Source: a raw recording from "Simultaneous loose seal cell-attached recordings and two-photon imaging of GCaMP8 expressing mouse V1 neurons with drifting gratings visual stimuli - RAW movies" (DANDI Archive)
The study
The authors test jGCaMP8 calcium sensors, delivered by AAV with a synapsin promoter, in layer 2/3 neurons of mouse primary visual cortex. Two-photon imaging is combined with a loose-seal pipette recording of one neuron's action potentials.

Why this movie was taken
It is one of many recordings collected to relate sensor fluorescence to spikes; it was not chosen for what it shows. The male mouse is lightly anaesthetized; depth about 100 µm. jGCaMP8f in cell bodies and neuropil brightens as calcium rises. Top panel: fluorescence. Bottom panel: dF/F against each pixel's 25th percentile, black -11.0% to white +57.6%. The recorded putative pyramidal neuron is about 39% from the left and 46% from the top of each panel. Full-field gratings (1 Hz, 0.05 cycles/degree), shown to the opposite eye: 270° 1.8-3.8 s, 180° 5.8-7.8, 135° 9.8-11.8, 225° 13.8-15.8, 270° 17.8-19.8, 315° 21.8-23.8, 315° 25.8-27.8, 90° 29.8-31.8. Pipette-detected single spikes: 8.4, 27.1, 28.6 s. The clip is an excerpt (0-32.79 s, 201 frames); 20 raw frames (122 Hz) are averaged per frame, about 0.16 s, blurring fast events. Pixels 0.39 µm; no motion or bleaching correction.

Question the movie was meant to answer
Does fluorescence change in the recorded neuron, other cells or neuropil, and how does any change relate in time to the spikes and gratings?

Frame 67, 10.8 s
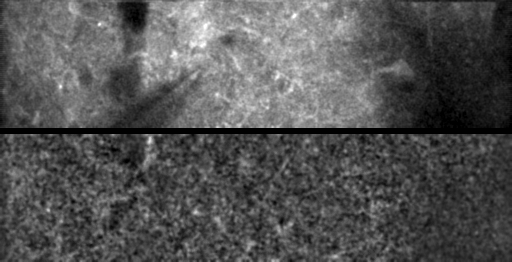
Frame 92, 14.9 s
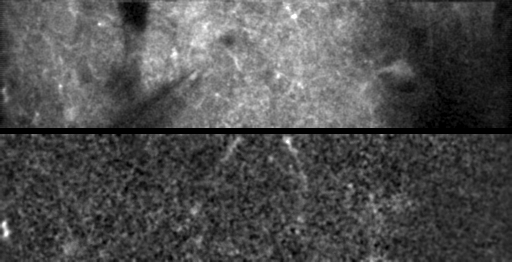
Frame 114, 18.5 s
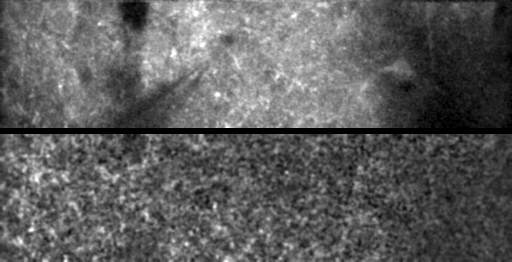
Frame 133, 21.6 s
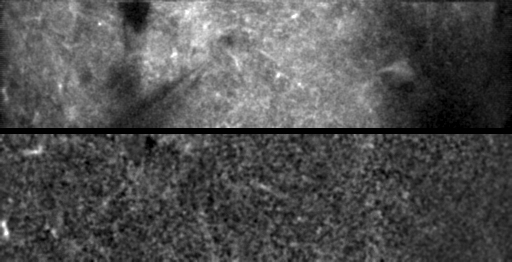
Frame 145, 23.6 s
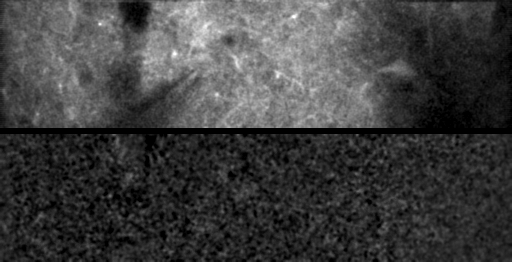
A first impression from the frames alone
Neuropil events recur about every 2-3 s, out of step with the 4 s grating schedule. Seen, using onset times from my notes: neuropil rises begin near 10.7, 13.1, 15.2, 18.0, 20.5, 22.5, 24.9, 27.1, 29.7 and 32.0 s. Successive gaps are 2.0-2.8 s, about 2.4 s on average, with near-rest frames between most events. Onsets drift through all phases of the grating cycle, some before a grating and some with none. Established: slow cortical oscillations below 1 Hz are common under anaesthesia. Inference: an ongoing network rhythm near 0.4 Hz may set when most rises occur, and gratings may only prolong or reset it. That would explain the inconsistent latencies (0.2-1.7 s) and could make rises look like visual responses. A weaker rise at 26.4 s and closer early events (7.5, 9.0, 10.7 s) do not fit perfectly.

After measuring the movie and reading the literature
Cortex brightenings recur without a demonstrable 2.4-second clock
In one recording from a lightly anaesthetized mouse, the visual cortex brightens again and again, often without regard to the moving stripes it was shown, but over the whole 33 seconds the brightenings are no more regularly timed than random slow fluctuations.

Tests that could not be run come first: 122 Hz data, blank trials, LFP and breathing were unavailable, so neither cause nor resetting by gratings can be tested.

The reader saw something real but probably gave it a clock it does not have. In this one clip, fluorescence across the field rises to about 8-18% above baseline many times in 33 s. Left and mid field move together with no lag at 0.16 s resolution. Lateral motion does not follow it; equally bright tissue gains more on the left than on the right, and the fine map of early events returns in late ones. That speaks for calcium activity in neuropil, although a vessel and a dark corner share the trace, so scattered or out-of-focus light contributes.

The listed gaps are indeed 2.0-2.8 s, but the list leaves out earlier rises at 0.3, 2.6, 7.5 and 9.0 s. Detected objectively, 13 events have gaps of 1.5-4.9 s with a spread (CV 0.38) like that of featureless slow noise passed through the same detector (0.40); stricter thresholds give 0.41 and 0.57. The autocorrelation has no peak near 2.4 s and the spectrum none near 0.4 Hz, which meets the reader's own refutation test. Simulated rhythms with the listed jitter never gave so low an autocorrelation in 400 runs, and the code found a clear 4 s grating rhythm in another mouse.

One result goes the other way. After 10 s, nine events at the most sensitive threshold are more regular than surrogates (CV 0.20, p=0.011-0.037). The effect disappears at both stricter thresholds, and the late autocorrelation does not survive correction (p=0.13). A short regular stretch is therefore not excluded.

The reader was right that most rises are not timed by the gratings: onset phase is scattered over the cycle and mean brightness is nearly equal with and without them. Yet both 270° trials gave the largest increases, against six small or negative ones. Two trials cannot establish tuning.

None of five other movies shows a significant 0.4 Hz rhythm; in four the rises are irregular, in one grating-locked.

The best explanation, inferred, is irregular synchronous ongoing activity in lightly anaesthetized cortex (0.5% isoflurane plus chlorprothixene) with occasional visual responses. The source treats neuropil as contamination and says nothing of its timing in the passages read. Coherent stimulus-independent neuropil fluctuation in this area and state is already published (PMC5519560). What remains is ordinary: a caution that single-trial neuropil rises may pass for visual responses.

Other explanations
1. A true ~0.4 Hz rhythm reset or prolonged by gratings (about 12%). For: 9 late events with CV 0.20 (p=0.011-0.037), lost at stricter thresholds. Against: no whole-clip autocorrelation or spectral peak. In 400 simulated 2.4 s rhythms with 0.33 s jitter (assumed shape and noise), autocorrelation was median 0.44, 5th percentile 0.27, never as low as the observed -0.06; with 0.9 s jitter 4% were. A rhythm confined to the last 22 s is not excluded. Reset by gratings was not tested; it needs many trials and blanks.
2. Grating-evoked responses with variable latency (about 8%). For: both 270° trials large. Against: phases unlocked in 8 trials, on and off means nearly equal, rises in blank intervals at 9.0, 13.1, 20.7, 24.9 and 32.0 s. The method does find locking elsewhere: rec_15986860 (R=0.99, 8 events) and, more weakly, rec_15986861 (mean response t=2.65, best of 20 offsets).
3. Motion, breathing, focus or laser change (about 5%). For: shared signal in the vessel and dark corner; an unexplained 0.757 Hz peak (global p=0.03). Against: small lateral shifts unrelated to brightness; unequal gain at matched baseline; reproducible fine structure. Axial motion and breathing were not measurable.
The apparent regularity of the list (CV 0.11) is best explained by which peaks were counted, with a possibly more regular late stretch.

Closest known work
NEAREST: PMC5519560 (opened, passages): layer 2/3 neuropil in mouse V1 under light anaesthesia with gratings; stimulus-independent fluctuations are highly coherent to at least 200 µm. Same: area, layer, stimulus, coherence. Differs: OGB/GCaMP6s, correlations rather than event timing. Left as new: only an interval description from one clip, which is not distinguishable from noise overall.
PMC9950142 (opened, passages): two-photon field calcium tracks LFP Up/Down states under isoflurane, median about 0.9 Hz; somatosensory cortex.
PMC7900541 (opened, passages): rat visual cortex slow oscillations, 0.1-4 Hz overall; peak 0.45 Hz in deep, 1.5 Hz (range 0.5-3.5) in light anaesthesia, so 0.4 Hz would fit deep better than light.
PMC3504086 (opened, passages): mouse V1 electrophysiology, irregular cortical and visually evoked bursts under deep isoflurane.
PMC10060165 (opened, passages): source paper.
PMC7728401 (abstract only): separating evoked from spontaneous calcium activity.

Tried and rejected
Autocorrelation and spectrum against 4,000 AR(1) surrogates. Six window/high-pass variants: one p=0.04, family-wise 0.13. Event detection at three thresholds against AR(1) and phase-randomised copies, whole clip and late window. Folding at 2.4 s explains 8% of variance, median over tested periods 7%. Regional autocorrelations show no strong peak; late left field reaches only 0.09 near 2.4 s. A first surrogate CV run gave NaN and was redone. Positive controls: simulated rhythms and rec_15986860. Other spectral peaks: rec_15986861 0.506 Hz (global p=0.02, second harmonic of its 4 s schedule) with one autocorrelation variant p=0.044; rec_15986833 0.31 Hz (global p=0.08).
EFFECT OF PROCESSING: 0.16 s averaging cannot create or hide a 2.4 s rhythm but blurs onsets and fast structure; the percentile baseline does not affect timing, as I used the fluorescence panel with gamma inverted. The 33 s excerpt is the main limit: about 13 cycles at most, in which red noise readily looks rhythmic.

